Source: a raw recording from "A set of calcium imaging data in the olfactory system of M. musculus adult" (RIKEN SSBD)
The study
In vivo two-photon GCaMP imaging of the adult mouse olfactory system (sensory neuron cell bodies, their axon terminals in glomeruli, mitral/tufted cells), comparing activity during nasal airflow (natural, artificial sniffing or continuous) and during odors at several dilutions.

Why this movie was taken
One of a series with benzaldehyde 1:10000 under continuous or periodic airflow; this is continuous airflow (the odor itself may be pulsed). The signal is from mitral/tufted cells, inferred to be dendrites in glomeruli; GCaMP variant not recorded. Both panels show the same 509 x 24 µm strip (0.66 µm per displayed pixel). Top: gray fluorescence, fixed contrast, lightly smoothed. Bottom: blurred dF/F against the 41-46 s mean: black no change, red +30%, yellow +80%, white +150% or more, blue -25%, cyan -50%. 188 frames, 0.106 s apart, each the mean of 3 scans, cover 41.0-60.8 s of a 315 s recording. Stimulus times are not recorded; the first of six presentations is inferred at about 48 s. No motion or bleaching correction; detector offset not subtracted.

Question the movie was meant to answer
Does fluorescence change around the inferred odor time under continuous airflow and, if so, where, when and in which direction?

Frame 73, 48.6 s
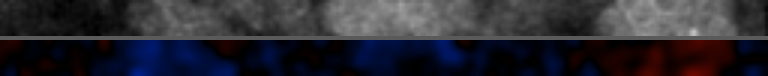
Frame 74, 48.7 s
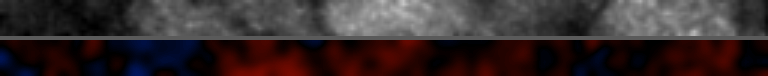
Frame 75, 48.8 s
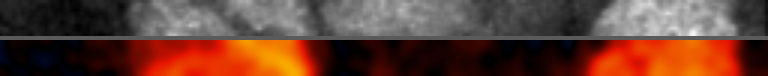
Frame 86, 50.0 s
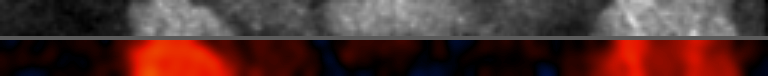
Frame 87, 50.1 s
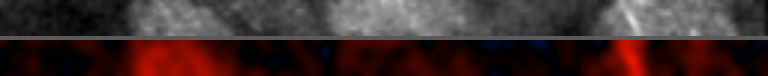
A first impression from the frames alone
Two response waves 0.6-0.7 s apart although airflow is labelled continuous. Seen: all three domains peak near 49.0 s, dip together at 49.4-49.5 s and peak again at 49.6-49.7 s. The companion periodic-airflow recording peaks twice at a similar spacing. Inference: a similar rhythm without imposed sniffs could come from the odor valve, residual breathing, or a feedback cycle in the bulb; a mislabelled airflow condition is less likely because the pre-odor sniff rhythm is absent here.

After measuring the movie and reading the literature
Two odor waves probably copy pulsed odor delivery
Three smell-processing spots in the mouse brain lit up twice, about 0.6 s apart, under a steady airstream; the spacing matches the 0.6 s artificial-sniff period of the partner recording, so the odor was probably delivered in two puffs, although no record of odor delivery exists to prove it.

No odor-concentration, pressure or breathing trace exists, and only one presentation in one continuous-airflow movie can be seen. What follows on cause is inference from timing.

The double response itself is real. Three of the bulb's glomeruli (3 of 3 named) brightened at 49.0-49.1 s, fell, and brightened again at 49.6-49.7 s, 0.58, 0.63 and 0.65 s apart. The excursions, +120 to +186%, far exceed pre-odor fluctuations of 3-11%. A fourth, the middle one, only dimmed. Displacement, clipping and duplicate frames do not explain it; averaging three scans can shallow a dip but not make one.

The companion recording, with imposed sniffs in the same field, is the ruler. Its sniff period is 0.60 s and its odor response also has two large waves, 0.56-0.60 s apart. Sliding it by 0.16-0.17 s lays it over the continuous response in 3 of 3 glomeruli, r about 0.96. The interval therefore matches the rig's sniff interval within one frame, although it is slightly longer in all three.

Yet steady air hardly carried that rhythm. The companion's sniff pattern had a gain of only 3-4% in the continuous movie, whereas an injected 10% was always detected. During odor itself the middle glomerulus showed no clear beat, but that test is weak. The simplest reading is odor puffs in a nearly steady carrier stream.

Three measurements soften this. After odor, a weak rhythm (gain 3.9%, p 0.03, uncorrected) runs in step with the waves; a leaking rig clock or a lingering bulb rhythm could both give it. The fall between waves is slower than the final fall in 3 of 3 glomeruli, so drive was reduced but not shown to stop. And the companion's left glomerulus has a third small wave that this movie lacks.

The record warns that the odor may be pulsed. The likely source, Iwata et al. 2017, was not readable; a later summary says odor phase shifts were lost without mechanical stimuli, which I take to need a periodic odor. The nearest paper opened, PMC9145232, already shows mitral/tufted cells following pulsed odor in constant airflow; PMC3027679 reports no slow rhythm under continuous clean air. If delivery was pulsed, nothing new remains.

I put pulsed delivery at 75%, a bulb-made rhythm at 9%, OFF rebound at 6%, residual breathing at 5%, mislabelled or switched airflow at 4% and artefact at 1%. The first reader named the odor valve among its candidates, so its interpretation is partly supported; its feedback reading is untested. A valve log or concentration trace would settle it.

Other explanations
1. Bulb feedback or a self-generated 0.6 s rhythm: 9%. For: no concentration trace; weak rhythm after odor, in step with the waves (gain 3.9%, p 0.03); incomplete fall between waves (3 of 3). Against: the interval equals a machine setting; the second wave equals the first in left; pre-odor rhythm not significant (p 0.10) and out of step (+0.20 s).
2. ON then OFF/rebound responses to one odor pulse of about 0.6 s: 6%. For: direction-selective concentration-change responses exist in M/T cells (PMC6397952). Against: 3 of 3 domains give both waves, the second 65-100% of the first, and the companion's two sniffs give a pair of the same shape.
3. Residual breathing or pulsation acting on a steady odor: 5%. For: rhythm gain of 3-4%. Against: any such rhythm is below about 10% of the imposed sniff. A small pulsation carrying odor cannot be excluded.
4. Airflow mislabelled, or pulsed only during odor: 4%. Against: mid, excited by each sniff in the companion, has a signed beat of +1.7% during main's odor (ordinary range -6.7 to +13.6%) against +13.7% in the companion's. This test is weak: an added 12% beat would read 13.7%, only at the edge of that range.
5. Motion, clipping, frame splice or processing: 1%.

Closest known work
NEAREST: PMC9145232 (opened, passages): mouse M/T cells follow temporally pulsed odors (2-20 Hz) with total airflow held constant by blank valves. Same: pulsed odor in constant flow gives pulsed output; coupling to 2 Hz pulses stronger than to constant odor in 17 of 32 cell-odor pairs. Differs: electrophysiology, breathing animals, known stimulus. Left as new if delivery was pulsed: nothing. Only if the odor was steady would a two-cycle response be new.
PMC3027679 (opened, passages): continuous deodorized nasal flow in rats never induced a slow rhythm; mitral cells are said to fire continuously. Same: hardly any rhythm before odor. Differs: no odor in that test, LFP.
PMC13330860 (opened, passages): one human sniff elicits and aligns theta oscillations in the bulb; nearest support for an intrinsic rhythm. Differs: human LFP, breathing.
PMC12506969 (opened, passages): secondary description of Iwata 2017.
PMC6397952 (opened, passages): the ON/OFF rival.
PMC6597857 (opened, passages): artificial inhalation, two-photon imaging of M/T cells; no continuous-flow match in the passages.
PMC7485133 (opened): no match for the searched words.
PMC8127944 (not opened, abstract): M/T population activity follows plume dynamics.

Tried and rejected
'Drive stops between waves': withdrawn. The fall between waves is slower than the final fall in 3 of 3 domains, and deconvolution gives near-silence with an assumed decay of 0.25 s but not with 0.14 s.
'No 0.6 s rhythm at all in main': narrowed. Residual gain 3-4%, p 0.10 before and 0.03 after odor.
Mid as a flow monitor during odor: kept only as weak evidence, since an injected 12% beat was separable at 42% of phases and odor also inhibits mid.
Peak times printed in a check have the wrong phase sign and are not used; a check has the corrected ones. A check stopped with an error in its last companion fall rates; main's were complete.
Clipping, duplicate frames, displacement: do not explain the waves.
Searches for a self-generated slow rhythm under constant flow with odor, and for OFF rebound: no match in titles and abstracts. PMC6596515 is not in the open collection.

